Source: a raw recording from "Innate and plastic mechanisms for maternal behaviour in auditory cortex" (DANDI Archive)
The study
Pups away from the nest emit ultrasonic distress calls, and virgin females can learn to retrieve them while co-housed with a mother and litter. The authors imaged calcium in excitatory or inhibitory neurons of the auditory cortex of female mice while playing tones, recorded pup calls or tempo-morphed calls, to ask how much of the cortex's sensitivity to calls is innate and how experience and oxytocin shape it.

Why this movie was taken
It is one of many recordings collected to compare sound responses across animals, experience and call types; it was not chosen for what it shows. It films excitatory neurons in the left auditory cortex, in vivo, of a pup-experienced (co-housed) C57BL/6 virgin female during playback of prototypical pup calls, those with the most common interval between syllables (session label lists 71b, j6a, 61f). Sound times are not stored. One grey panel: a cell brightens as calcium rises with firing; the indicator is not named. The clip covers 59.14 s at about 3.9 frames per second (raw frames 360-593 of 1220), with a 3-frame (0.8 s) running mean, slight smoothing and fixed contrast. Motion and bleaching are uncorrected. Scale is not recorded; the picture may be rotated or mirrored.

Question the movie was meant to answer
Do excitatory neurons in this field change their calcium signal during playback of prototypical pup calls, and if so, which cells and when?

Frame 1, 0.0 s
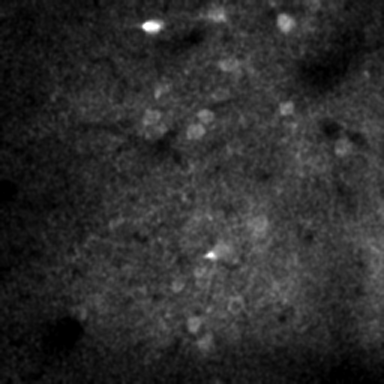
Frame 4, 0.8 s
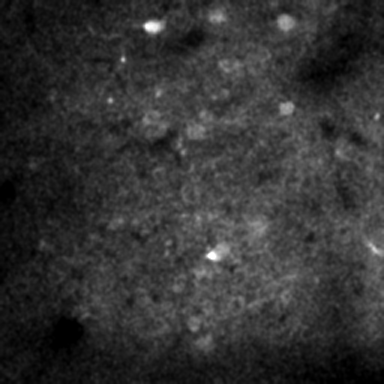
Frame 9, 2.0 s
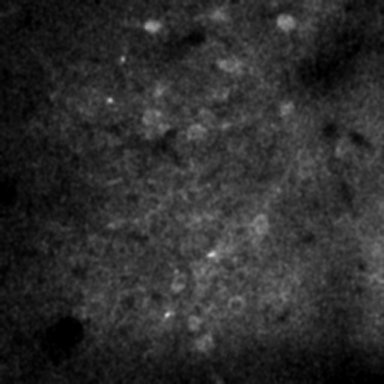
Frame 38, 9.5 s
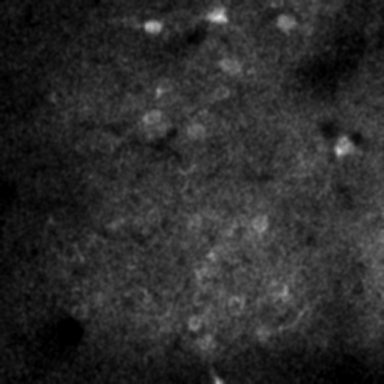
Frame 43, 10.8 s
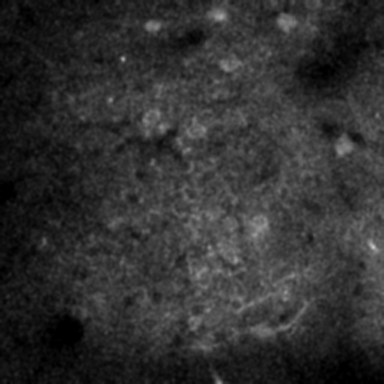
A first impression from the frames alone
Neuropil rises fall on a roughly ten-second grid with one omitted slot and one weak slot. Seen: strong field-wide rises with the same two puncta come near 1.0, 11.0, 31.7 and 41.9 s. The missing slot near 21.4 s falls in the quietest stretch for somata (20.2-23.3 s), and the weak rise near 52.2 s, almost without puncta, falls on the next slot. Inference: a repeated drive, possibly the playback, reaches the fibres on most slots but fails or is gated on some. A difference in call identity between slots (three labels are listed) could also explain the pattern. The grid was found after looking and covers only six slots.

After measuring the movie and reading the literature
Fine fibres may follow a five-second sound clock
In mouse auditory cortex the background glow tends to rise on a shared five-second beat, probably the sound playback, and one pattern of tiny fibres returned on 4 of 12 beats in one movie, so the "missing" ten-second beat may simply be one of the 8 beats without that pattern.

The decisive test, matching to a sound log, cannot be run, and no single movie of six proves a rhythm alone (p 0.059 to 0.45). What follows rests on combining movies and on one pattern in one movie.

Auditory cortex tissue glows between cell bodies because dendrites and axons carry the indicator. The first reader saw this background brighten about every ten seconds with two tiny spots, one beat missing and one weak. The peaks are there: 1.0, 11.0, 31.8, 42.0 and weakly 52.5 s. But similar peaks sit between beats at 13.8, 17, 25, 27 and 45 s.

Recordings of 1220 and 2020 raw frames suggested a 20-frame unit, 5.12 s. Aligning six movies by raw frame number makes 20 frames the strongest of 209 neuropil periods (p 0.0063 after searching all periods; 0.040 with one movie per mouse, four mice). Without the main movie, a pre-set 20 frames still passes (p 0.0023), but a searched period does not (0.126). Four of five other movies peak near the main movie's phase; the naive one does not. Separate recordings should not share a spontaneous phase, so I infer playback. Mean soma brightness shows no lock, though sparse single cells could still respond.

Within the main movie, 4 of 12 slots share a fine spatial pattern even with the puncta masked: held-out r 0.145-0.210, against at most 0.049 elsewhere. The missing and weak slots lack it, as do six more. A search of every quartet at every offset recovers the same four events. One call in three would give about four of twelve, and three labels are listed; this is untested.

Against this, all four slots are even-numbered (3% under random order) and even slots exceed odd ones here (p 0.007), so alternate-trial gating or fatigue remains possible; 0 of 5 other movies alternate. The main movie's strongest repeat is off grid (raw 408 and 463), and template-free recurrence favours 20 frames in only 2 of 6 movies. A second proposed class failed, and local rise onsets were not clock-locked in the main movie. Motion contaminates 15980561 and 15980569, not evidently the main movie. The running mean broadens peaks but cannot align separate recordings; the excerpt's 12 slots are few.

The source paper was not readable. The nearest result opened shows stimulus-specific evoked assemblies distinct from ongoing ones. What is left is a candidate clock, testable on all raw frames, and one recurring fine-process pattern: probably a new case of a known kind.

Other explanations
1. One drive gated or failing on a ten-second rhythm (first reader). For: even-odd difference in the main movie p 0.007, post hoc; 4 of 4 pattern slots even. Against: 0 of 5 other movies alternate; 40 frames weaker than 20 (0.135 against 0.203). 20%.
2. Fatigue on alternate presentations. For: the same even-odd difference. Against: same non-replication. 10%.
3. Spontaneous assemblies falling on the grid by chance. For: off-grid assembly repeats at raw 408/463, r 0.325; single-movie periodicity not significant. Against: shared phase across movies. 20%.
4. Motion or brightness artefact. For: in 15980569 amplitude tracks motion, r 0.75; 15980561's recurrence blocks coincide with shifts. Against: main-movie shift about 1 px, r -0.11; motion regression keeps 20 frames first. Under 5%.
5. Processing. A 3-7 frame running mean broadens peaks and links neighbouring frames but cannot make a 20-frame period or align separate recordings; circular shifts keep the smoothing. Excerpting limits the main movie to 12 slots, so chance order and phase are poorly controlled; fixed contrast clips bright puncta, so their amplitudes are lower bounds. Out-of-focus soma light could enter neuropil, though mean soma ROIs do not lock.

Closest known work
Nearest: PMC9534770 (opened): in awake mice, sound-evoked auditory-cortex assemblies are stimulus-specific and distinct from ongoing ones; thalamocortical terminals were imaged too. Same: a repeating on-grid pattern beside a different off-grid assembly. Differs: known sound times, cell ROIs with neuropil subtracted, no pup calls reported in the passages read. Left as new: only a candidate 20-frame clock for these recordings and one fine-process pattern on 4 of 12 slots.
PMC5614559 (opened): single thalamic boutons in auditory cortex respond to tones. Differs: labelled axons; our puncta are unidentified.
PMC12685297 (opened): repeated sounds activate differing ensembles, another ground for gaps. Differs: cell bodies, tones.
PMC8387235 (opened): pup-call responses in co-housed virgins' left auditory cortex. Differs: photometry and single units.
PMC5830453 (opened): tagged neurons and pup vocalizations. Differs: electrophysiology.

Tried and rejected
Ten-second grid as primary period: weaker than 20 frames; alternation in 0 of 5 other movies. Second slot class (raw 380, 420, 540): failed held-out test, own r -0.018, 0.118, 0.369, elsewhere up to 0.275. Local rise onsets at 20 frames: rank 66 of 124 in the main movie, 73, 50, 3, 103 and 6 in the others. Top-2% bright pixels: not locked, p 0.50. Template-free recurrence: best at 20 frames in only 2 of 6. Slot 360 begins one frame before the clip, so its baseline is short. First held-out test lacked onset differencing and was weaker: slot 360 gave 0.133, below its own 95th percentile of 0.305. One script failed and was rerun.

